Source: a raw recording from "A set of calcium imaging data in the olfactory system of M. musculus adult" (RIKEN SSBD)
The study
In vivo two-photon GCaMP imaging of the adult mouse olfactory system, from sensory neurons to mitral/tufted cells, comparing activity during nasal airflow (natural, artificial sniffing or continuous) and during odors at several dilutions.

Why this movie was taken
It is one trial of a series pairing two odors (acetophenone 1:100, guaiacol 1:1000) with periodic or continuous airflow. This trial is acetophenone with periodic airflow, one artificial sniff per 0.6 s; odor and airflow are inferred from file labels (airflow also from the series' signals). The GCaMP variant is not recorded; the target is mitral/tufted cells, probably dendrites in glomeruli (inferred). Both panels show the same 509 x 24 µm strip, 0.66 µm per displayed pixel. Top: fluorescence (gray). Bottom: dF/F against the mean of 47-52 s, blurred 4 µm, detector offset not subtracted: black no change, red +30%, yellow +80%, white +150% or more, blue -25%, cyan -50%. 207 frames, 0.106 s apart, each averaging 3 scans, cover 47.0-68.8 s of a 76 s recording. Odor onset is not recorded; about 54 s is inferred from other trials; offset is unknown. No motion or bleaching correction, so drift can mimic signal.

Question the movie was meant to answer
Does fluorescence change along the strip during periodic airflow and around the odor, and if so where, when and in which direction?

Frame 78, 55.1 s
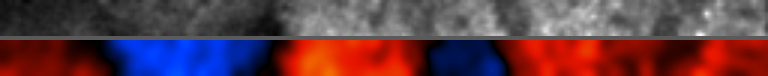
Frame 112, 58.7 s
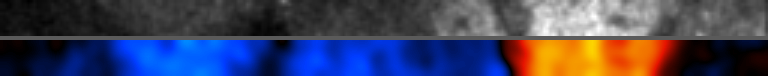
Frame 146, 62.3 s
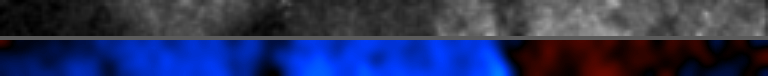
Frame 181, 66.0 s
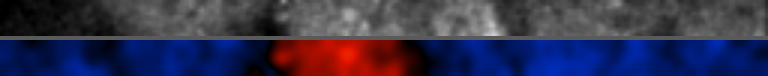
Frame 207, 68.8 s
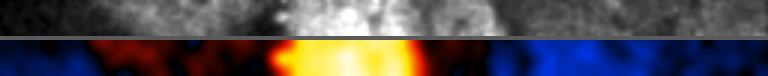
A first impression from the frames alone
A glomerulus bursts, falls silent, then returns after the odor in sniff-by-sniff steps that exceed its odor response. Seen: the middle patch surges to about 80% above its 47-52 s mean on the probable first odor sniff (54.5 s), manages about 35% on the next, then sits about 20-25% below with almost no rhythm. From 63.4 s, about 3 s after the probable odor offset, its bursts climb over many sniffs to about 100-110% and are still high at the last frame. A post-odor response that outgrows the odor response and escalates over about nine sniffs is unusual for brief rebound from inhibition. Known from other mice: strong odors can silence sensitive glomeruli, probably by depolarization block of sensory neurons, with delayed rebound (PMC11633753). Inference: falling residual odor may pass from a blocking to a strongly driving concentration, so the patch would read out the tail of odor clearance; disinhibition is the rival.

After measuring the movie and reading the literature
Silenced odor patch returns at inverted sniff phase
In two of two matching trials from a mouse's olfactory bulb, one patch of output-neuron dendrites responds briefly to an odor, falls silent, and about three seconds after the odor probably ends returns with growing bursts that are larger than its odor response and come nearly half a sniff away from their usual moment.

The cause was not tested: these files have no sensory-axon signal, dose series, drug or airflow trace. What follows is one patch, two repeats, probably one animal.

The reported sequence is real. The patch, probably one glomerulus seen through mitral/tufted dendrites, rises about 75% on the first acetophenone sniff and about 30% on the second, then sinks below baseline and loses its airflow rhythm. From about 63.4 s, some 3 s after the inferred odor end, bursts return and climb to about 110% at the last frame. The second acetophenone trial repeats this almost sniff for sniff. Guaiacol drives the same patch on every sniff without silence or rebound, in three of three trials. In the single acetophenone trial with continuous airflow the burst and silence recur, but recovery is only a smooth return to about baseline that fades again.

The most informative result was not in the first reading. The returning bursts come at the wrong time in the sniff. Against a neighbouring patch as clock, 24 of 24 peaks before odor fall at 0.76-0.84 of the cycle, and 18 of 18 rebound peaks at 0.35-0.40; after guaiacol 28 of 28 stay at 0.79-0.86. Fitted cycle by cycle, the shift is 145-166 degrees even in the first small bursts. Other patches also move, by up to about 20 degrees in clear rhythms and 42 in a weak one, but none inverts. Drift under 1 um, saturation under 1% and averaging of three scans cannot invert one patch alone.

This counts against residual odor simply exciting the patch at each sniff, because bursts should then arrive near the normal odor phase. I favour depolarization block of sensory neurons with escape in the other part of each sniff, at about 45%. A 2024 study describes brief response, silence and delayed, dose-dependent rebound in mitral/tufted glomeruli, and finds the adaptation already in sensory terminals (PMC11633753). Bulbar disinhibition is a serious rival at about 32%: in three of three acetophenone trials recovery begins 0.3-0.6 s after another patch's odor response ends. Also against my reading, the phase does not return towards normal within 5 s, and one patch with a similar burst and silence shows no rebound. Against disinhibition, another suppressed patch recovers soon after odor end at nearly normal phase.

Silence with delayed rebound is therefore known. What is left as new, in the papers opened, is the inverted sniff phase, its growth over sniffs and its absence in one continuous-airflow trial. The probable source paper, on phase coding, could not be read and may show this.

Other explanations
1. Bulbar inhibition and disinhibition (about 32%). For: in 3 of 3 acetophenone trials MID starts to recover 0.3-0.6 s after patch C falls to baseline (C 62.57, 62.67, 61.83 s; MID 63.20, 63.20, 62.14 s); C and D normally run near antiphase to B, and the rebound phase (+139 deg) lies near theirs. Against: patch A is suppressed as deeply but recovers soon after odor end (60.8-61.2 s) at nearly its normal phase, without MID-like overshoot in the periodic trials; growth lasts at least 5 s after C has ended. Common clearance of odor could also explain the C-MID timing, so this does not decide.
2. The reader's simple version, residual odor exciting the patch on each sniff (about 15%). For: delay and escalation. Against: odor-driven sniffs peak at 0.65-0.84 of the cycle, apart from the failing sniffs at about 0.5, and rebound bursts at 0.35-0.40.
3. Switch between tufted- and mitral-dominated signal (about 5%): baseline sniff coupling separates these cells (PMC7378796); not testable here and does not explain the growth.
4. Motion, bleaching, display or sampling artefact (under 3%): see observation details.

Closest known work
Nearest: PMC11633753 (opened): ethyl tiglate, mouse mitral/tufted glomeruli. Strong odor gives a brief response, a fall below baseline and a delayed rebound (1.35 dF/F, N = 9) whose delay rises with dose; the adaptation is also in nerve terminals and is attributed to depolarization block. Same sequence; differs in odor. Left as new: inverted sniff phase, growth over sniffs and its absence in continuous airflow, none found in the passages read.
PMC7378796 (opened): sniff-locking and odor-evoked phase shift in putative mitral cells; no post-odor rebound in passages read.
PMC6597857 (opened): inhalation-linked dynamics and phasic suppression; no block or rebound found.
PMC8059884 (opened): diverse glutamate input dynamics; no such inversion found.
PMC11908152 (opened): non-monotonic glomerular responses; no match for rebound or offset.
PMC6397952 (abstract only): responses to concentration decrements.
PMC9757753 (not available): title reports depolarization block in olfactory sensory neurons.

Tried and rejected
Rejected: copied trial; general phase inversion; indicator lag with large transients, since the first cycles at 0.11-0.16 amplitude are already shifted 146-153 deg; periodic airflow alone, by 2 guaiacol trials; lateral motion. Averaging: each frame averages 3 scans over 0.106 s, about 5.7 frames per 0.6 s sniff; this blurs peaks but acts equally on every patch and cannot invert one. Gamma and blur do not alter phase: gray and colour panels agree. Of the analysis cut off in a check, the movie 84-88 phase tables and MID peaks printed; the rest was rerun in a check. A subtraction of 30% of patch B gave -140/-142 deg, but was compared with a gap-subtracted baseline, so it is not relied on. Not testable: dose, input versus bulbar origin, direction of shift, behaviour after 68.8 s. The strip is 24 um high, so out-of-view parts of the glomerulus are unknown.

